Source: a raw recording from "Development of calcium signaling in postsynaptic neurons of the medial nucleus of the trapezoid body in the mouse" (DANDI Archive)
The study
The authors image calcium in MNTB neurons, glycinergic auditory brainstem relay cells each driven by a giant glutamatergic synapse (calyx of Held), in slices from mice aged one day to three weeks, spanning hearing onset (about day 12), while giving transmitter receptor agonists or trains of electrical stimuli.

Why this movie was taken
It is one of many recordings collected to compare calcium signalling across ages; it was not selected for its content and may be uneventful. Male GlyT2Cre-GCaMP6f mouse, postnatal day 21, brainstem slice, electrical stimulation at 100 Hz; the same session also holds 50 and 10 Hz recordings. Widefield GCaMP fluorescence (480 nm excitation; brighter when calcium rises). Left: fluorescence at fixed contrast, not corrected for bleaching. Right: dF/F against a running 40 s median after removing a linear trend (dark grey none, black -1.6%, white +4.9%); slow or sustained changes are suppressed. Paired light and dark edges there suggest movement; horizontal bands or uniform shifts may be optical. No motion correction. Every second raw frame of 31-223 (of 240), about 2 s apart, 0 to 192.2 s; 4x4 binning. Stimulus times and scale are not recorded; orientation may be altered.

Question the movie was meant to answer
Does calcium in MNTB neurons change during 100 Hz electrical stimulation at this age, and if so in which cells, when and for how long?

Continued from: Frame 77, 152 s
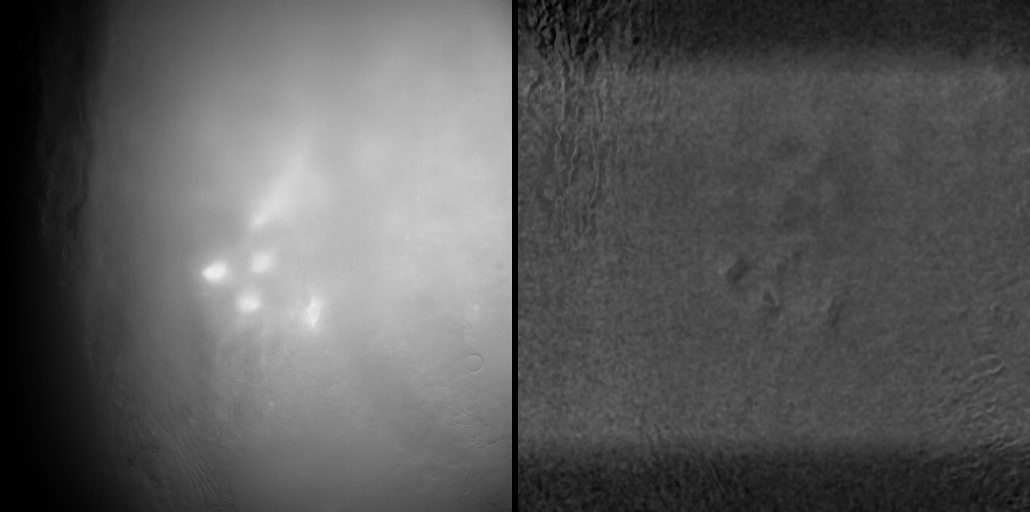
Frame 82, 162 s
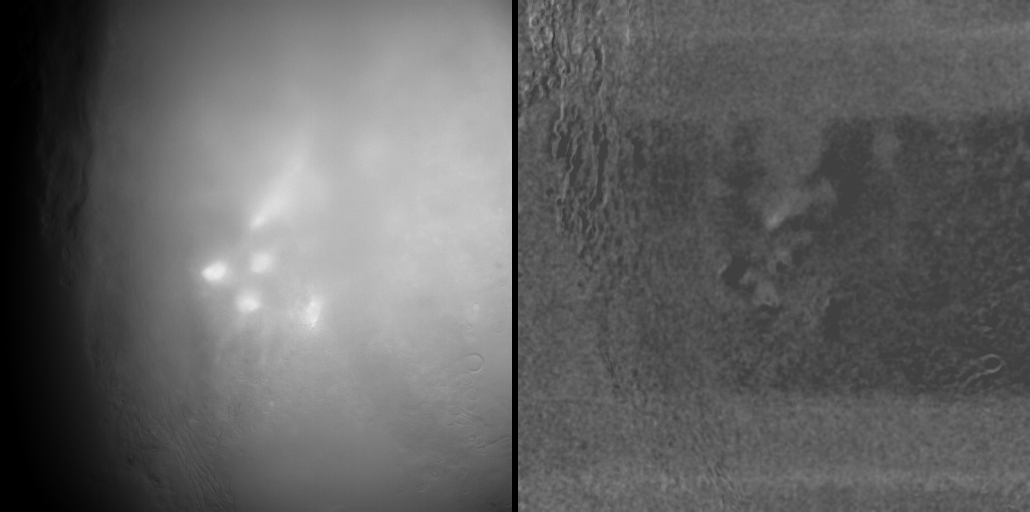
The elongated profile takes a second step up, from about 4% to just over 5% above its brightness at 102 to 104 s, mostly between 154 and 160 s. The gain is strongest at the end nearest the somata and has no paired dark edge. Calcium building up further in a dendrite or deeper neuron could do this. However, the step comes as the tissue jumps slightly away from the slice edge and returns by 162 s, the slice-edge tissue shifts sharply at 158 s, and the profile becomes crisper. The upper and lower somata gain only about 0.3% with it, their partial light patches being mostly movement. A brief change of focus is therefore the likelier cause of this step.

The soma nearest the edge shows no further rise and no fall. Its dark patch, and that on the streaked profile, become smooth and by 162 s match a broad zone near zero change, so they are not evidence of falling calcium. The timing of this step with movement means that it cannot be credited to a train.

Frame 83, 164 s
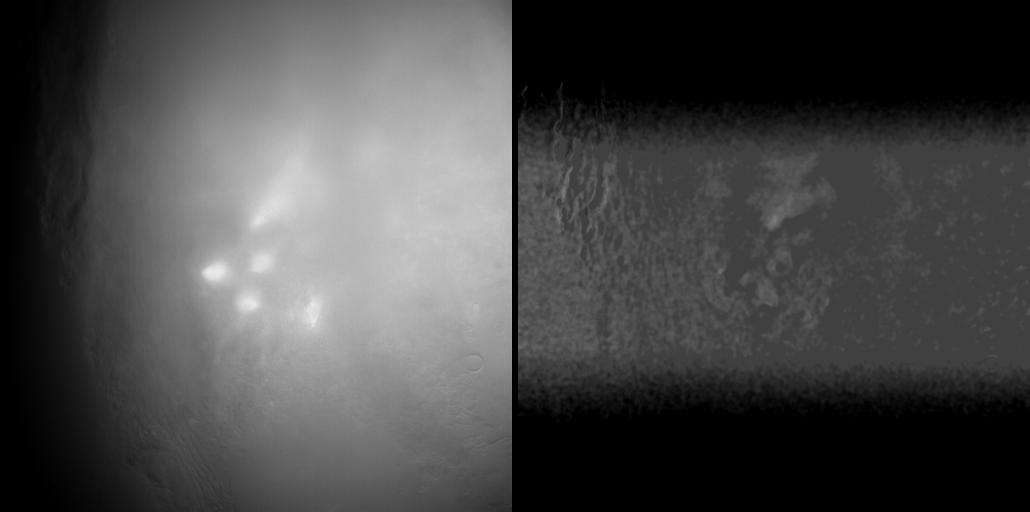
The elongated profile keeps its raised brightness through 164 s, strongest at the end nearest the somata, and neither decays nor clearly grows. GCaMP6f usually fades within about a second after a brief burst, so a single transient cannot account for a brightness that has built up since about 124 s. Only continuing calcium entry, very slow clearance in a dendrite or deeper neuron, or a lasting change of focus could hold it; the profile is also sharper than it was, so focus remains likely.

The lower soma is light over more of its body, while the upper soma has a light ring around a centre near zero change. The streaked profile gains patchy flecks. None of these somata has gained brightness relative to nearby tissue since 162 s, so the patches do not show several cells responding weakly. Much of the central field sits at a smooth zero, which marks steady change in one direction and can conceal small decreases. The slice-edge tissue is still mottled. The margins' deep dimming is again optical and hides cells there.

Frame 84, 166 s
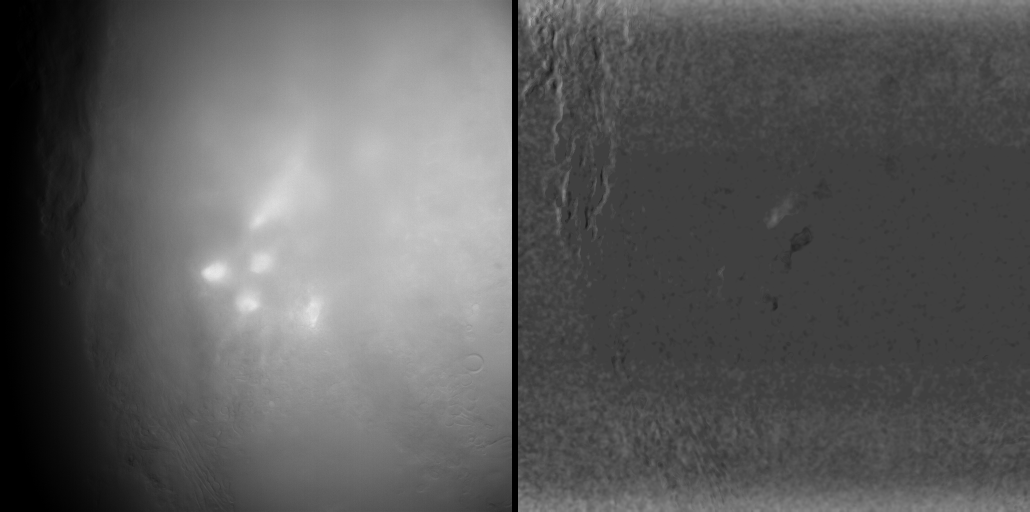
The light patches shared by several MNTB cells disappear because the whole field dims, not because calcium is cleared. The patches on the lower and upper somata and on the streaked profile vanish within 2 s, together with the faint lightening of the tissue around them, as fluorescence falls by slightly under 1% across cells and cell-poor tissue alike. The somata keep their brightness relative to nearby tissue. The central field now sits at a smooth zero that would conceal weak signals in dF/F.

The elongated profile also keeps its raised brightness relative to its surroundings, although in dF/F only a narrow light streak at its near end survives. A dark patch lies beside it, toward the upper soma, and another marks the lower soma's flank facing away from the slice edge, as slight movement would leave. These edges show that movement contributes, but they do not cancel the profile's sustained rise, which could be slow calcium accumulation or refocusing. The margins' rebound is optical, and reveals shifted edge tissue but no responding somata.

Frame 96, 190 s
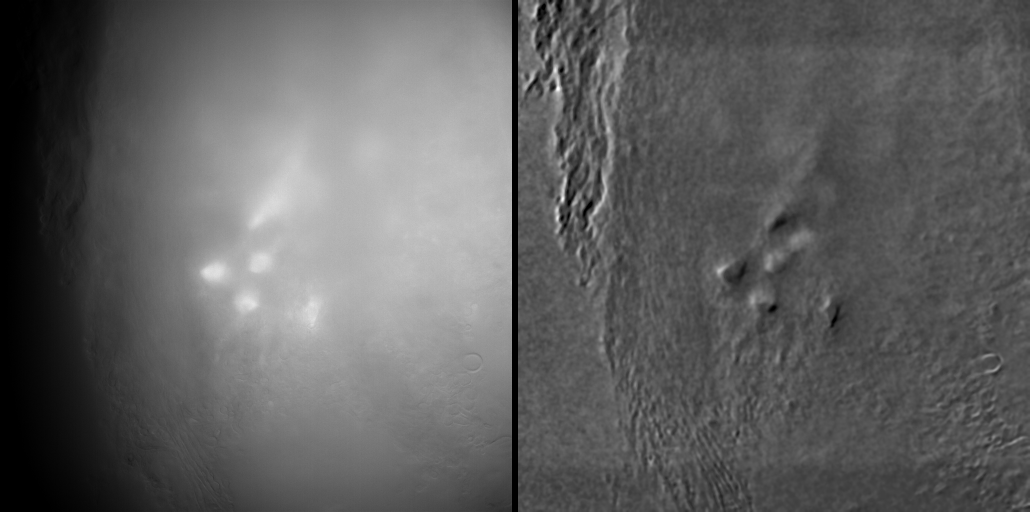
The MNTB neurons show no new calcium rise, and movement dominates what changes. The cells pause and drift very slightly away from the slice edge to about 176 s. They then creep toward it again and speed up after 184 s, ending beyond their earlier position by about 5% of a soma's width. The soma nearest the slice edge therefore carries a dark crescent on its edge-facing flank from 174 to 182 s, but by 190 s that flank is light and the opposite one dark. The slice-edge tissue reverses polarity too, and the lower soma, streaked profile and surface ring show matching paired edges at 190 s. Calcium entry or clearance would not reverse contrast across cells and surface tissue together.

The elongated profile's near end turns from light to dark in dF/F, while the dark patch beside it turns light, but its brightness relative to nearby tissue barely changes, staying about 5% up. Its earlier rise is thus sustained and simply absorbed into the running median. The soma nearest the edge slips by about 0.5% from its raised level, and the whole field dims until about 180 s, probably optically or by bleaching.

The upper soma lightens from 186 s. However, its light area extends into the gap toward the elongated profile, and its real gain is only about 0.3%, so drift and refocusing are likelier than a calcium rise.

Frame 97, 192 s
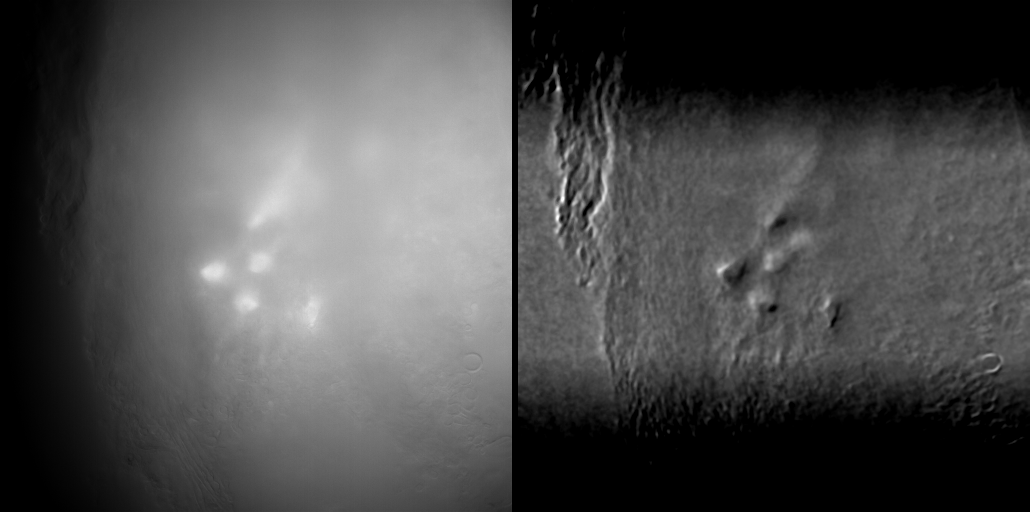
The MNTB neurons end the movie without a convincing response to a train. Over these last two seconds the soma nearest the slice edge keeps its light edge-facing flank and dark opposite side, and the lower soma, streaked profile and surface ring keep their paired edges, because the tissue is still creeping toward the slice edge, though more slowly than in the previous few seconds. The upper soma's light patch hardly grows and still reaches into the gap toward the elongated profile, so it gains no support as calcium entry into that cell. The margins' collapse crosses cells and cell-poor tissue and is again optical.

Across the movie, no neuron shows a rapid cell-wide rise and decay that could be timed to a 100 Hz train. Single cells brightened slowly at different times: a blurred deeper spot before 92 s, then the soma nearest the edge and the elongated profile after the focus shift. These are possible slow calcium loading, or focus drift. The train itself probably fell within the focus shift at 92 to 98 s, which could have hidden a small response. Efficient buffering and extrusion in mature cells, failed recruitment, poor cell health, or transients missed between frames fit equally well, so this recording cannot show that P21 neurons do not respond.

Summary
MNTB principal neurons normally turn calyx of Held input into fast glycinergic inhibition. Spiking and NMDA receptors can admit calcium, which buffers and pumps then limit, so GCaMP6f should brighten across a soma when entry outpaces removal. Here no cell shows a rapid rise and decay of that kind. From 0 to 92 s the three bright somata keep their brightness and sharpness and creep slowly toward the slice edge, while a blurred, probably deeper neuron brightens by nearly 2% from about 46 to 76 s. Between 92 and 98 s the slice jumps and the focal plane changes: the lower soma loses its dark centre while a hazy neighbour sharpens into a streaked profile. Two slow, one-way rises follow. The soma nearest the slice edge gains about 3% from 104 to 140 s, and the elongated profile gains about 4% from 124 to 144 s, then steps to over 5% by 160 s and stays there. Rims on the cells come from drift, a brief jump at 156 to 162 s and faster creep after 184 s.

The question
This movie does not clearly answer the question. No identified neuron shows a cell-wide rise and decay that could be assigned to the 100 Hz train, so no responding cell, onset or duration can be given. Stimulus times are not stored, but three P14 recordings of the same length and stimulus in this dataset show cells brightening by several percent, with tissue movement, between 92 and 96 s. The train was therefore probably given here at that time too, and the focus shift is probably linked to it. No comparable field-wide rise is seen, only a slight dimming, but a response of a percent or so could be hidden by the shift. The P21 recording of the same length shows only a weak, field-wide rise without cell outlines at that time, also confounded by light changes. The slow rises start before the likely train or about ten seconds or more after it, and do not decay promptly, so they are not secure responses. Failed recruitment would look the same.

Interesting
1. A few somata are far brighter than the surrounding tissue throughout. Strong GCaMP6f expression, raised resting calcium or poor health could cause this, and the evidence cannot separate them. In neonatal cortical slices, neurons filled with GCaMP after slicing injury did not join stimulus-evoked activity [PMC11232372], so poor health could also explain the silence. Patch recording, a viability dye and ratiometric calcium measurement would test this.

2. The lower soma has a bright rim around a dark centre until 92 s, but not at 98 s or 102 s. The centre is possibly a nucleus excluding GCaMP6f, with moderate confidence; its loss probably reflects refocusing, since neighbours blur or sharpen together. Indicator entering the nucleus, described in injured neurons [PMC11232372], is less likely over so few seconds. A nuclear dye and repeated z-stacks would test this.

3. The deeper spot, the soma nearest the slice edge and the elongated profile brighten one after another, each over twenty to thirty seconds and without a dark counterpart. Slow calcium loading in single cells is plausible for the first two, with low to moderate confidence, because neighbouring somata keep their sharpness; for the elongated profile, which sharpens markedly, refocusing is at least as likely. A calcium-insensitive dye in the same cells, with focus-locked imaging and time-stamped trains, would separate the two.

